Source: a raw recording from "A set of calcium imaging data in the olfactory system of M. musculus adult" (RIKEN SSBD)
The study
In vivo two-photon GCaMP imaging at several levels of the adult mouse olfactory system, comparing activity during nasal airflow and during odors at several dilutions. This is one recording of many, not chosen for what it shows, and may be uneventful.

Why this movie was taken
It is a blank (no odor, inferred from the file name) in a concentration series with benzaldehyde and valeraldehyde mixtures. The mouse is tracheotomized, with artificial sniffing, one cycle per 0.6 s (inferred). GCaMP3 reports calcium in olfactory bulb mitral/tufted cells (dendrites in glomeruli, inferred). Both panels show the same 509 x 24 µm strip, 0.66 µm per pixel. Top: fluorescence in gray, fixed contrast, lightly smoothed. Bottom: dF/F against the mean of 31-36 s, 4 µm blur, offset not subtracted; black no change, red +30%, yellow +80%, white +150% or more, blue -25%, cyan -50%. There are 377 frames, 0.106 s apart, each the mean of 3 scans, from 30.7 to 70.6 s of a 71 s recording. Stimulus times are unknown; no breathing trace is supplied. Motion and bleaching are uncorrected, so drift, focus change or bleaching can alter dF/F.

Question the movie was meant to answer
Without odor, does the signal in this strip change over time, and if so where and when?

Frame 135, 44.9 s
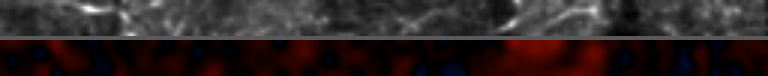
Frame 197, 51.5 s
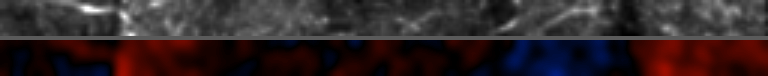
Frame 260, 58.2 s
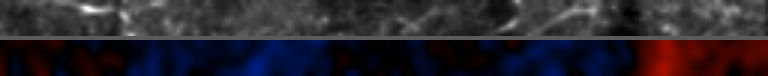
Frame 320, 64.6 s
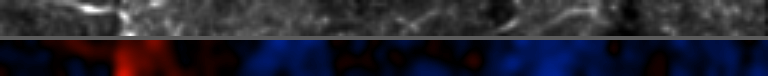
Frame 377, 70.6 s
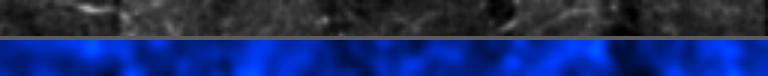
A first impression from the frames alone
One glomerulus-sized domain sinks for about seven seconds without odor while still following the sniff. Seen: from about 62 s this domain falls progressively to about -25% near 69.2 s. Its negative area ends at the dark gaps, the neuropil beside the bright process is raised at the same time, and the dendrites keep their pattern. The earlier measurement found its sniff swing reduced by about a third, so level and sniff response fall together but the rhythm is not lost. Inference: one glomerulus loses sensory drive or gains periglomerular/short-axon inhibition, so a blank can contain a decrease that would be read as odor suppression in an odor trial. The depth is similar to that reached by the whole strip when the rhythm fails at the end, as if most airflow-supported calcium had been removed from this glomerulus alone. Reservations: a local axial shift of this dendrite-rich area could do the same, and the partial recovery before 70.1 s should be judged at matched sniff phase.

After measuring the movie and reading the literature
One smell-map unit dims during no-odor trial
In the one no-odor recording examined, one of six patches of a mouse's olfactory bulb, about the size of a glomerulus (the unit of its smell map), slowly lost about a fifth of its displayed signal over seven seconds while still pulsing with each sniff; why it did so is not known.

What cannot be tested comes first. There is one blank, one event, no focus reference and no stimulus record. The observation is therefore firm, and the cause is not.

With each artificial sniff the strip brightens and dims every 0.6 s without odor. From about 62 s, one of six domains sinks to -18.5% at 68-70 s while the other five lie between -9 and +3%. About 15 points of this fall occur after 62 s; the rest is earlier drift. Its largest 6-s change, -14.7 points, is more than twice anything it showed before (-6.3). Another domain, F, fell by up to 8.7 and B rose, so the sinking domain fell most but not alone. Its sniff rhythm keeps its phase and shrinks by about a third, imprecisely.

Display and averaging did not make this: odd and even frames agree, as do both halves of the strip. In-plane movement is tiny, and bright and dim structures lose similar fractions. The local pattern stays at 0.995, while other recordings of the strip match at only 0.68-0.86. A local focus shift is thus unlikely, but dimming of mean and swing together would also follow from it, and it stays open.

The odor trials show that this domain can be pulled down. It dips just after odor onset in four of four, more than its likewise dipping neighbours C and D. In one of four, valeraldehyde 1:8100, profile and edges match the blank closely (r 0.97); in the other three, r is 0.49-0.62 because a neighbour is excited. At matched depth, sniff amplitude in the blank is like that under odor. I had first read a difference here, and that was wrong. That the domain reached its no-airflow level is not shown either.

The reader's 'loss without odor' therefore holds as a description. Loss of sensory drive and local inhibition are both untested. The fall also begins near the time at which odor ends in the other trials, after a brief rise in three domains, so a valve or flow switch may have triggered it. Against this, the matching onset step is ordinary (12th of 22), the domain's steepest drop comes later, and no odor trial shows a late fall.

Nearest work opened is PMC13116878, which describes glomerulus-specific, airflow-dependent basal activity. Odor-suppressed glomeruli are described in PMC11908152. What remains new is one example of a seconds-long fall in one unit of one blank, and a caution that a blank can contain a decrease as deep as weak odor suppression. The probable source paper could not be read. More blanks of this mouse with valve times would decide between a spontaneous and a switch-related origin.

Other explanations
The first two are versions of the real fall and share its 75%.

1. Untriggered local fluctuation (about 45%). For: domains wander by up to 6.5 points in 6 s before 61.5 s. Against: E's fall is over twice that and is a single event.

2. After-effect of a valve or flow switch, or trace odor, in the blank (about 30%). For: the fall follows a brief C/D/E rise at 61.4-61.8 s, when odor ends in the odor trials; B and C step near 55.6 s; joint score reached by 0.7% of shifts. Against: only about 8 independent shifts, times picked after looking; the strongest step is at 60.9 s, and the 55.4 s step ranks only 12th of 22 local maxima, so the score is carried by the later time; E itself does not step at 55.6 s and steps most at 63.2 s; 0 of 4 odor trials show a late fall. Stimulus times are inferred.

3. Local axial shift (about 12%). For: no reference channel; multiplicative loss; similarity to the first seconds declines in all domains (0.96-0.99), and over 57.8-65.8 s E is lowest (0.993 against 0.996-0.999). Against: loss stops at the domain's edges; E pattern 0.995 against 0.68-0.86 in other recordings (whose displacement is unknown); F's pattern drifts more (0.958) with little loss.

4. Local blood-flow or absorption change (about 6%): not testable; it can be glomerulus-sized.

5. Bleaching (about 3%). Against: neighbours scanned alike do not follow; B rises.

6. Global state change alone (about 4%). For: C, D and E share slow changes (r 0.67-0.73). Against: B moves oppositely (E-B r = -0.35).

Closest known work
Nearest opened: PMC13116878 (passages), glomerulus-specific basal activity maps in awake mice. Same: activity uniform within a glomerulus, airflow-driven, state dependent, with calcium fluctuating in active glomeruli. Differs: ratiometric reporter, maps stable over days to weeks. Left as new: one fall over seconds in one glomerulus-sized domain in one blank.

PMC11908152 (passages): mitral/tufted glomeruli suppressed by odor through intra- and interglomerular inhibition, possibly acting on spontaneously active input. Differs: odor-evoked.

PMC3778317 (passages): diagonal-band stimulation raises mitral/tufted firing for 2-35 s; four units suppressed for about 2-10 s. Same: time scale. Differs: stimulated, single units.

PMC3610170 (passages): respiration-locked GCaMP2 signals. Differs: no single-glomerulus decline in passages read.

PMC13066794 (abstract opening only): persistent OFF responses after odor. Differs: real odor.

PMC3166066 (abstract opening only): tests receptor-neuron activity as driver of spontaneous mitral/tufted activity. Differs: single units, rat.

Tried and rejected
- My earlier claim that odor cuts the sniff more than the blank at similar depth: tested at matched depth, came out against; withdrawn.
- My earlier claim that E reached the no-airflow level: not supported by the last frames; withdrawn.
- My earlier 'selective' onset dip: C and D dip too; reworded.
- First phase-correlation script failed, replaced with a 1-px control.
- Display and averaging: same -14.8 points in odd and even frames; -15.6 and -14.0 in upper and lower halves. Three-scan averages give about 5.6 frames per sniff, enough for rhythm but slightly blunting amplitude, equally early and late. The single-line kymograph and chosen frames did not create the fall. The 31-36 s baseline enlarges it by earlier drift. The uncorrected black level affects depth. A 24 µm strip cannot show the whole glomerulus.
- Repeated frames, saturation and in-plane motion do not explain it.

